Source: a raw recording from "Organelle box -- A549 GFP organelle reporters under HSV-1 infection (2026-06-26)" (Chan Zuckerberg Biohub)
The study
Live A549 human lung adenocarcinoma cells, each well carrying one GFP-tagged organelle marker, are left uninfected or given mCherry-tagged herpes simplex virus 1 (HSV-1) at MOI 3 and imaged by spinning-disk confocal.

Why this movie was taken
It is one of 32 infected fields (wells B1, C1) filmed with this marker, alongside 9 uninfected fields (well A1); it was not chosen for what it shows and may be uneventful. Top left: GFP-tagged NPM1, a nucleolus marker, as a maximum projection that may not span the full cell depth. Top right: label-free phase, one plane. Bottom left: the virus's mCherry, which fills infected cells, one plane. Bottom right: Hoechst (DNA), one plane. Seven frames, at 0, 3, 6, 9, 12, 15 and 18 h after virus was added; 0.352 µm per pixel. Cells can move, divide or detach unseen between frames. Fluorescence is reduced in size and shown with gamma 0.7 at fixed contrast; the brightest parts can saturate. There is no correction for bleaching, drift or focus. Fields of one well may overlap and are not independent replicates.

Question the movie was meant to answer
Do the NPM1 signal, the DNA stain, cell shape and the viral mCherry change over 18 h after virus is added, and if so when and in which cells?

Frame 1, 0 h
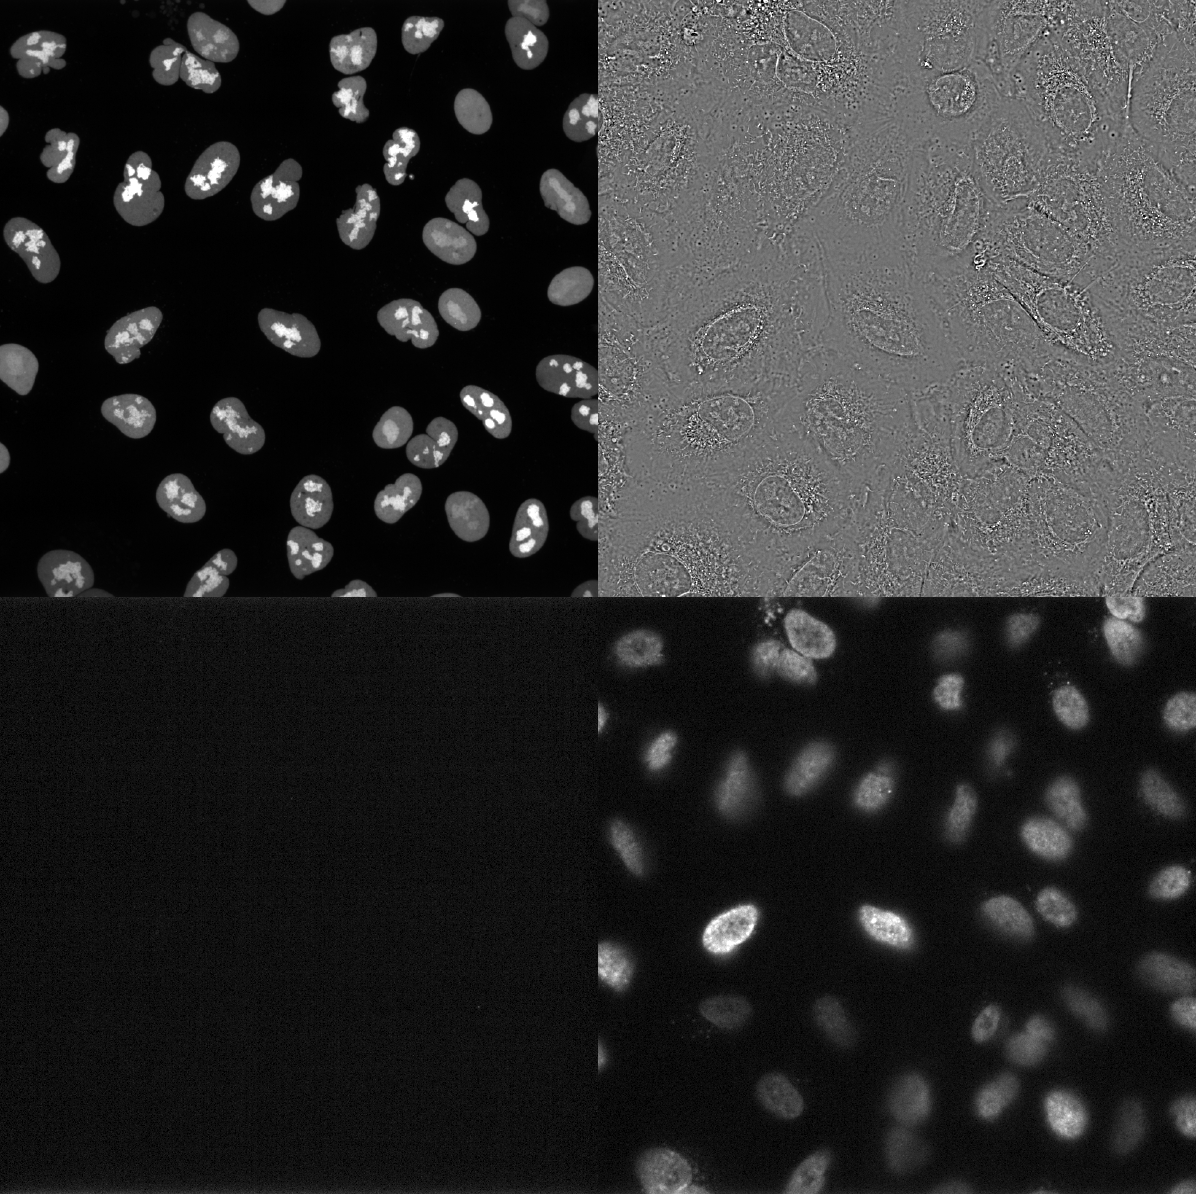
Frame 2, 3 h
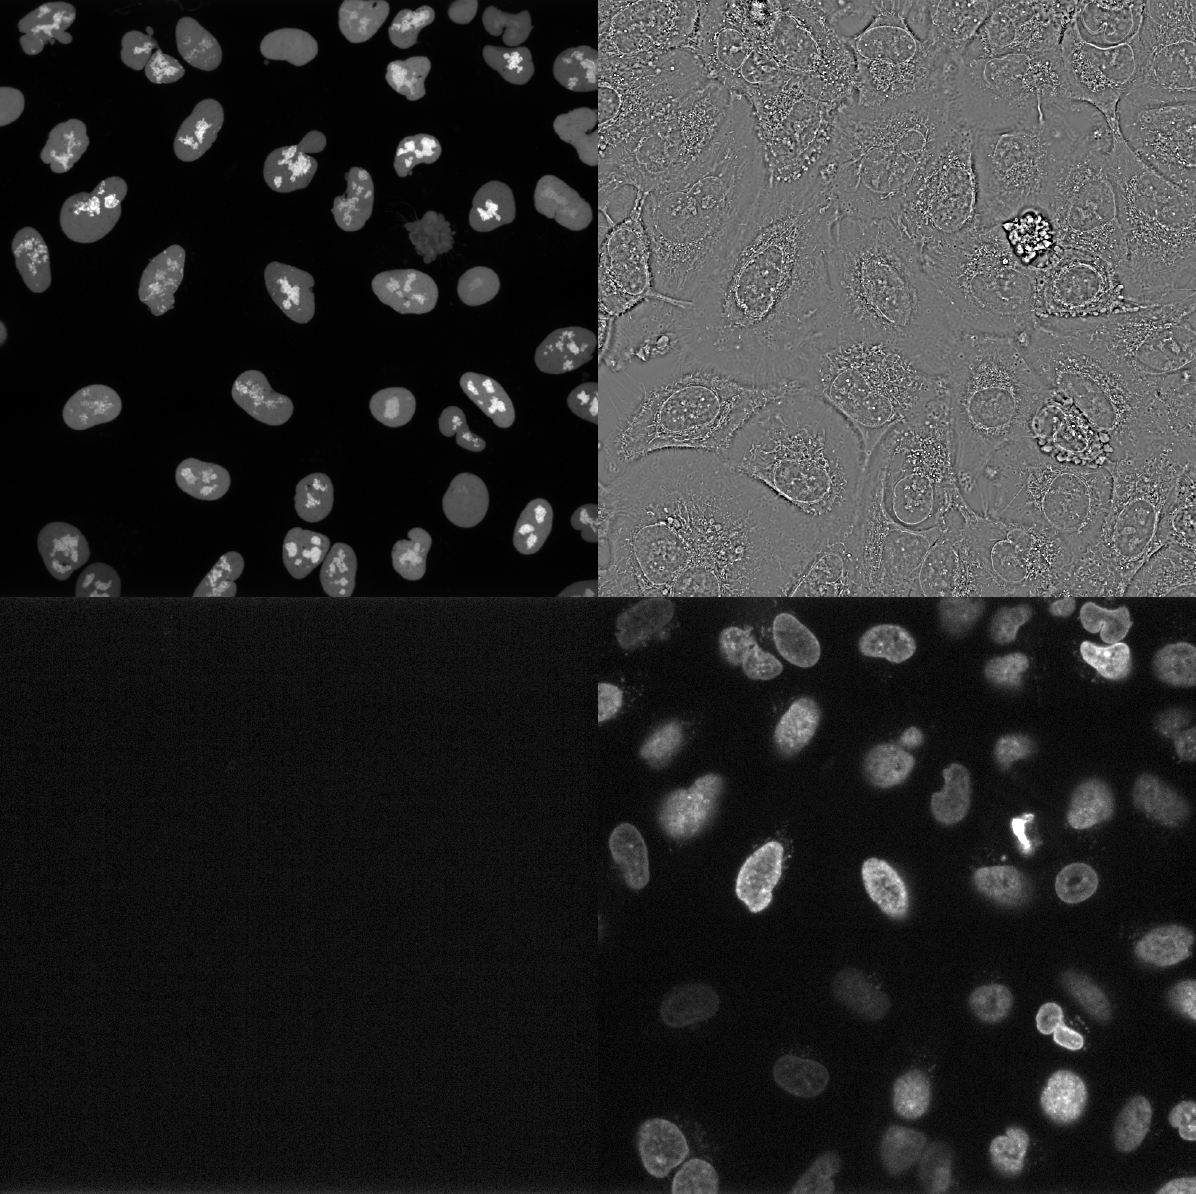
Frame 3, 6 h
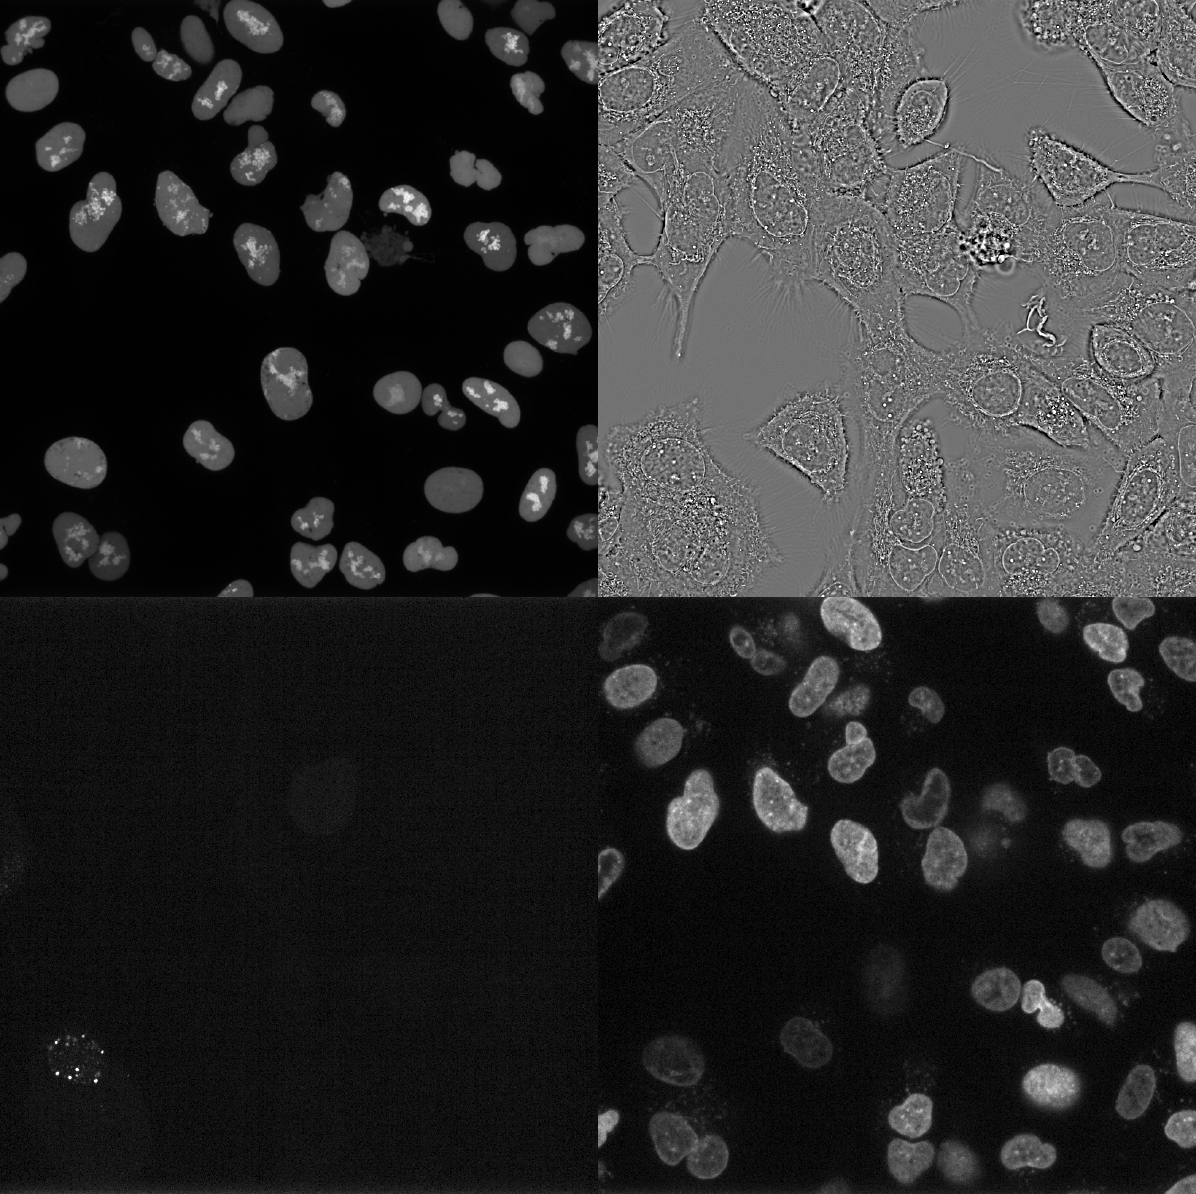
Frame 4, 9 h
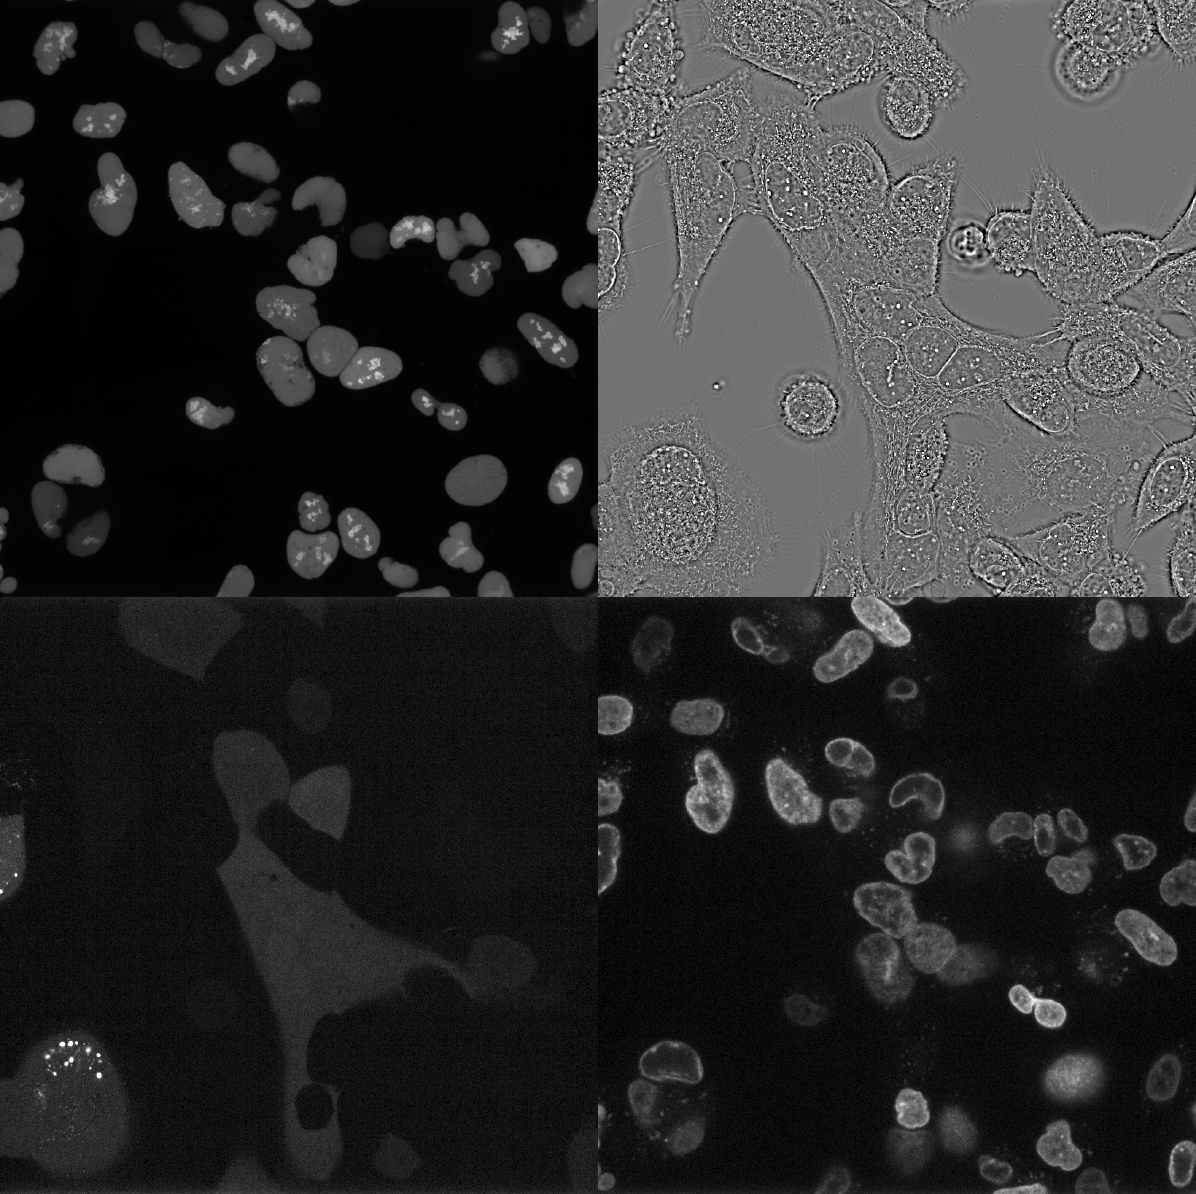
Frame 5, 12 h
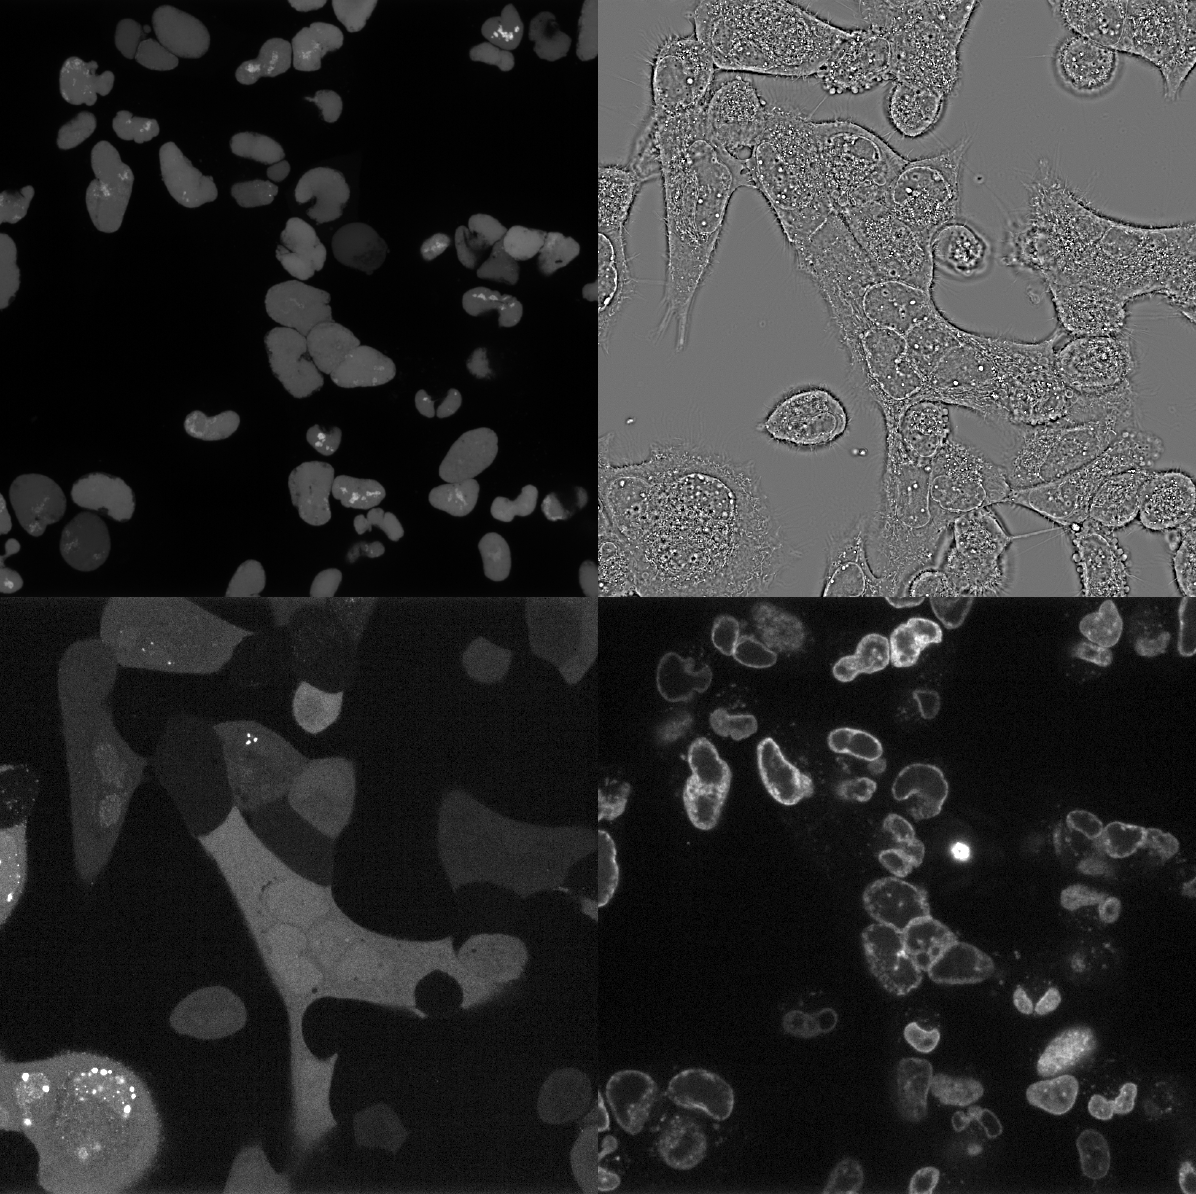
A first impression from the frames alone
Nucleoli turn lacy and granular before any viral reporter appears. Frames: NPM1 bodies that are solid at 0 h become lacy or granular in many cells by 3 h, with no mCherry anywhere. At 6 h reporter-negative nuclei are finer still, and the nucleoplasm does not brighten in step. Per the notes, uninfected fields keep smooth nucleoli. Knowledge: the granular component depends on ongoing rRNA supply, and HSV-1 immediate-early proteins act within hours. Inference: the texture change is an early infection readout, perhaps reduced rRNA synthesis or altered condensate cohesion, distinct from the later full dispersal. A response to virus binding or an inoculum component is also possible.

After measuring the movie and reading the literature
Many nucleoli loosen within 3 hours of HSV-1
In wells given herpes simplex virus, the nucleolus (the nucleus's ribosome factory) became grainy in 37 of 92 measured nuclei by 3 hours, before the viral reporter could be detected in them, against 4 of 80 in the one uninfected well, and the grainy nucleoli were also losing their marker protein.

What could not be tested comes first: there is no mock-inoculum or inactivated-virus control, no early infection marker, no z-stack, and only one uninfected well. One test that could be run went against the reader: texture does not change ahead of NPM1 loss.

The granular component of the nucleolus, marked by NPM1-GFP, sits in A549 nuclei as mostly smooth, solid bodies. In the main HSV-1 field these break into grains and strands by 3 h and become finer and dimmer at 6 and 9 h. Three other infected fields do the same; uninfected fields stay mostly smooth.

Among reporter-negative measurable nuclei, 37 of 92 in four infected fields exceed the control 95th percentile for texture at 3 h (13 of 25 in the main movie), against 4 of 80 in four uninfected folders, two of them identified only by inference. At 6 h it is 41 of 70 against 4 of 82. No mCherry-filled cell is visible in the main movie at 3 h. Matching nucleolar contrast one to one leaves the difference, 38 of 49 pairs. So many nucleoli change early, though not all: 55 of 92 stay under the cut, and one field, C1_6, is weak. Texture is also slightly higher at nominal 0 h.

Nuclear edges stay sharp, and blurring or dimming control nucleoli lowers the measure. The maximum projection still leaves a small chance that thinning or rounding shapes the grain.

In linked nuclei, nucleolar excess fell by over 20% in 41 of 52 infected against 6 of 51 uninfected, and texture rose in 39 of 52 against 24 of 51. Where contrast held, texture rose in only 6 of 15; where it fell, in 33 of 37. Loosening and depletion therefore look like one process, probably the start of the known dispersal. The nucleoplasm does not brighten, but a projection cannot separate protein loss from dilution. At 9 h contrast falls with mCherry while texture does not track it.

HSV-1 dispersal of NPM1 is known and involves UL24. The nearest paper opened says B23 is not markedly affected until after 8-14 h in fixed HeLa cells; the early, partial change in live cells is what remains new. ICP22, reported to inhibit CDK9, is a candidate because CDK9-class inhibitors disperse nucleolin in 2-3 h; that link is inference. A simple rRNA shut-off is less attractive, since rRNA synthesis is reported to persist.

Mock inoculum, inactivated virus, ICP22- and UL24-null viruses, and 10-min full-depth stacks with nascent rRNA labelling would decide.

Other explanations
1. Virus binding, tegument protein or inoculum/medium component without viral gene expression: about 17%. For: very early, reporter-negative, no mock or inactivated control. Against: grades into full dispersal in the same fields; varies between cells.
2. Well, expression or handling baseline: about 8%. For: tex slightly higher at 0 h, more nuclei without measurable nucleoli in B1 at 0 h, one control well. Against: change within fields from 0 to 3 h (39 of 52 linked infected vs 24 of 51 control).
3. Imaging artefact: about 5%. The GFP is a maximum projection of unknown span, so thinning, tilt or rounding of a nucleolus could alter apparent grain, and dilution could hide a nucleoplasmic rise; this cannot be excluded without stacks. Against: edge sharpness unchanged (0.552, 0.535, 0.532; controls 0.53-0.55); blurring or dimming control nucleoli lowers tex (0.126 to 0.088 or 0.099); controls projected the same way are stable; nuclear area unchanged in linked nuclei (ratio 1.00 vs 1.03). Saturation near 0.
4. Pol I inhibition alone: disfavoured on shape, as CX-5461 is reported to give compact spherical nucleoli (abstract), but not measured.
5. Loss of NPM1-GFP versus dilution into a larger volume, for the absent nucleoplasmic rise: cannot tell.

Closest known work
Nearest opened: PMC2885023 (passages read): HSV-1, HeLa, MOI 5, fixed cells. Same: NPM1/B23 eventually disperses. Differs: says, with Calle 2008, that B23.1 is not markedly affected until after 8-14 h and uses it to delineate the nucleolus at 7 h. What is left as new: grain plus partial NPM1 loss by 3 h, live, in A549, in reporter-negative nuclei.
PMC3019417 (opened): UL24 involved in B23 redistribution in HSV-1 infection and sufficient when expressed alone. No early granular stage or time course in the abstract.
PMC9412354 (passages read): KSHV; states HSV-1 dispersal of NPM1 is known and partly depends on late UL24, and that rRNA synthesis continues only slightly below normal.
PMC10723795 (passages read): CDK9-class inhibitors disperse nucleolin into droplets in 2-3 h; not viral, different protein.
PMC4169428 (abstract; full-text search for nucleolus or time terms gave no match): ICP22 binds CDK9.
PMC5722503 (passages read): Pol I aids HSV-1 ICP0 expression; no HSV-1 nucleolar morphology in those passages.
Calle 2008 and Lymberopoulos 2011, the primary papers, were not opened.

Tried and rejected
A distinct texture-only stage: tested in linked nuclei and not found (6 of 15 rise when contrast holds). A fixed-threshold nucleolus mask gave the same direction but mixed brightness with shape; replaced by peak-relative masks and noise-corrected texture. The first reporter cut in a check ignored the red background gradient and left 5 nuclei at 6 h; replaced by a row-corrected cut at the uninfected 99th percentile, which still calls a few 0 h nuclei positive. The contrast window in a check left medians of 3.3 vs 4.2, so one-to-one matching was added (3.18 vs 3.40). Perimeter roughness was weak. A last search was refused, none left.

